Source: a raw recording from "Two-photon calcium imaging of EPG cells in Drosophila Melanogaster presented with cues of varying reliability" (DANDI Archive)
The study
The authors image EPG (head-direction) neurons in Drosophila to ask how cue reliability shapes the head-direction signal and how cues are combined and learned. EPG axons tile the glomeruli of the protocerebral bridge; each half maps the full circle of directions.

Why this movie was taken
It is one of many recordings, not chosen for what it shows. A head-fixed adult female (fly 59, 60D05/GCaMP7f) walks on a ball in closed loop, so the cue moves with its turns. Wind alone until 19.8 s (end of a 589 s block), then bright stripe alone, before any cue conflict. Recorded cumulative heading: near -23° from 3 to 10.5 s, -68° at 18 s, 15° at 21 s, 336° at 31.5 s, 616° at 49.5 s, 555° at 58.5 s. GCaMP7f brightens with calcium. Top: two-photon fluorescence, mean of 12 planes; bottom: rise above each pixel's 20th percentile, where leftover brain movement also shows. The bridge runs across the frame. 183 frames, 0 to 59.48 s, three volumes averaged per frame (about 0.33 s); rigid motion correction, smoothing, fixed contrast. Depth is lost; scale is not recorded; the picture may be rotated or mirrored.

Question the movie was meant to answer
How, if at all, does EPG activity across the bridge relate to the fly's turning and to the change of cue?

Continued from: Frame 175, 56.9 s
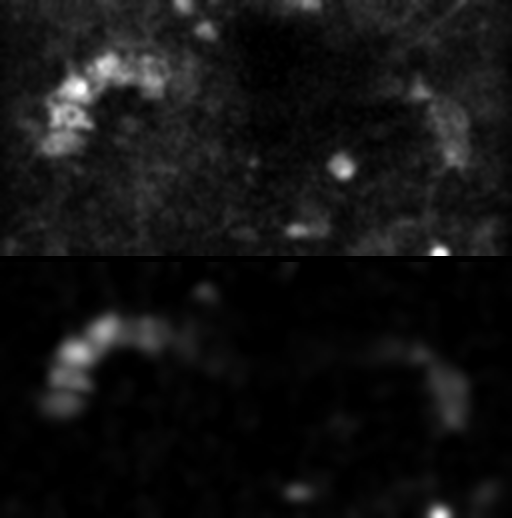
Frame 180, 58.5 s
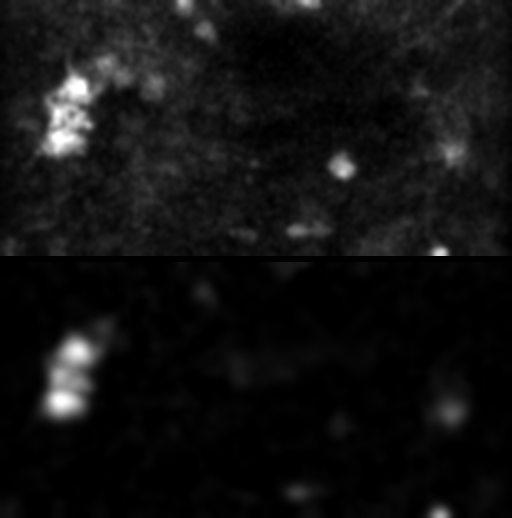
The EPG bump turns back in the positive-turn direction by about one glomerulus, then nearly holds, so its furthest position at 56.9 s was a momentary overshoot. By 57.2 s the lateral-most glomerulus of the better-lit half rebounds, while the fifth from that end falls nearly silent. The fourth fades more slowly, leaving the three lateral ones dominant by 58.5 s. The opposite lateral end also reappears. Heading is 555° at both 57 and 58.5 s, so no net turn drives this return; the bump probably settles back by itself, and the slow tail may combine inhibition of the trailing side with GCaMP7f decay.

The position now mismatches heading clearly. Heading of 555° (equivalent to -165°) is opposite to 15° at 21 s, yet the bump sits close to its place then and near 31.5 s. Since 50 s it has retreated nearly four glomeruli, while heading fell by about 60°, little more than one. Over the preceding rise of 280° from 31.5 to 49.5 s it advanced two to three glomeruli where six were expected. Low gain for sustained turns together with drift could explain this; a missed rapid circuit could not, because it would add eight glomeruli, and a single re-anchoring to the stripe would leave later turns followed in full.

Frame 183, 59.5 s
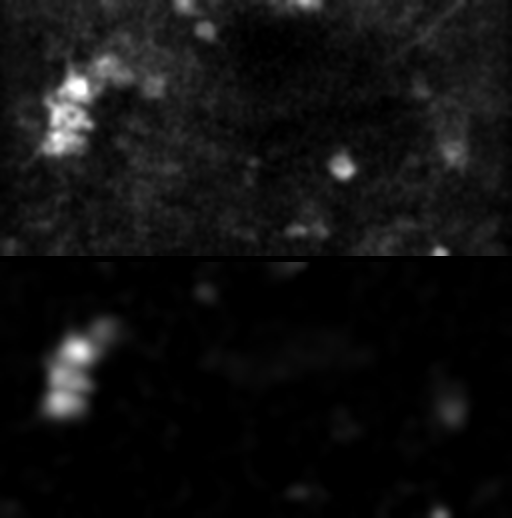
The EPG bump leans back toward the midline side of the better-lit half by less than half a glomerulus, the direction of earlier negative turns. Calcium falls gradually in the lateral-most glomerulus from 58.5 to 59.2 s, while the third from that end stays the peak and the fourth gains slightly. The opposite lateral end also dims, as a partner bump leaving there would. A slow turn relayed weakly by PEN neurons is possible, but so is small drift of the bump, since no heading is recorded after 58.5 s.

The recording ends with the compass still a single bump, more than one glomerulus wide. It slides between neighbours in both halves, and no jump followed the cue change. Under wind, and for the first seconds of the stripe, its larger steps fitted turning in direction and roughly in size. Later under the stripe many short steps still went the way the fly turned, but the bump did not add them up: heading gained 540° between 21 and 58.5 s, and the bump ended within one glomerulus of where it had been. Low gain and drift fit this better than one re-anchoring to the stripe; swings without a recorded net turn suggest the anchor was weak.

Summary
EPG neurons hold the fly's heading as one activity bump, copied in both halves of the protocerebral bridge. In other work, recurrent excitation and broad inhibition confine it, PEN neurons move it with turning (PMC5440168), and ring neurons bring wind and visual direction through inhibitory synapses, plastic at least for vision (PMC12724720).

Under wind, the bump stayed nearly fixed while heading held near -23° (3 to 10.5 s). It weakened until 11.1 s and recovered by 12.4 s. It then moved about one glomerulus medially by 18.3 s and started back by 19.3 s, before the stripe replaced the wind at 19.8 s.

Under the stripe, it reached the lateral end of the better-lit half and began wrapping around the map (21.2 to 24.5 s), then returned by 29.7 s and rocked there. It wrapped around again at 39.9 to 44.4 s, swung back and forth until 54.9 s, and re-entered the better-lit half by 56.9 s. At 59.5 s it remained a single bump, sliding between neighbouring glomeruli.

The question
Under wind, the larger bump steps matched turning in direction and roughly in size (-23° early, -68° at 18 s, 15° at 21 s), with both halves moving together when the partner bump was visible. No separate jump followed the cue change: the shift in progress had begun before it, and the bump still followed the fast turn from 15° to 118° (21 to 22.5 s).

From about 3 to 5 s after stripe onset, the bump fell behind. Heading gained 601° between 21 and 49.5 s, about thirteen glomeruli, but the bump never strayed more than about four and a half from its place at 21 s. From 25.5 to 30 s it even drifted against a 63° positive turn. Short steps still tended to go the way the fly turned, yet after 540° of net turning the bump was back within one glomerulus of its 21 s position. This fits low gain and drift better than one re-anchoring. It is not a general effect of the stripe: in another fly given the same switch (fly 60), the bump followed about 550° of a 561° turn, while a third (fly 53) tracked poorly. One recording cannot show that losing the wind caused the change.

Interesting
1. The bump faded for seconds while nearly keeping its position, then recovered about two seconds or less after steady heading ended. EPG position and firing strength may be controlled separately, with movement raising strength, as in other work (PMC5440168). The fading is clear; the movement link is moderately likely. Aligning bump amplitude with ball speed, and silencing candidate walking inputs, would test it.

2. The bump repeatedly reversed by about one to two glomeruli between 45 and 55 s, often in under a second (for example 50.0, 51.0 and 51.6 s). Recorded heading supports the swings near 48 and 49.5 s, but is almost flat around 51 s and from 52.5 to 55.5 s. Internal wobble under a weak anchor is therefore likely for some swings, though swerves between the 1.5 s samples could be missed. I am confident of the movement in both halves, not of its cause. Continuous heading, and the same flies in darkness or with PEN neurons silenced, would separate these.

3. The bump moved backward by about one and a half glomeruli between 24.5 and 30 s while the fly kept turning positively. It may have been pulled toward a direction already linked to the stripe, or drifted. The mismatch is clear; the cause is uncertain. Repeating the cue switch in this fly, and checking whether the bump returns to the same stripe offset each time, would test this.

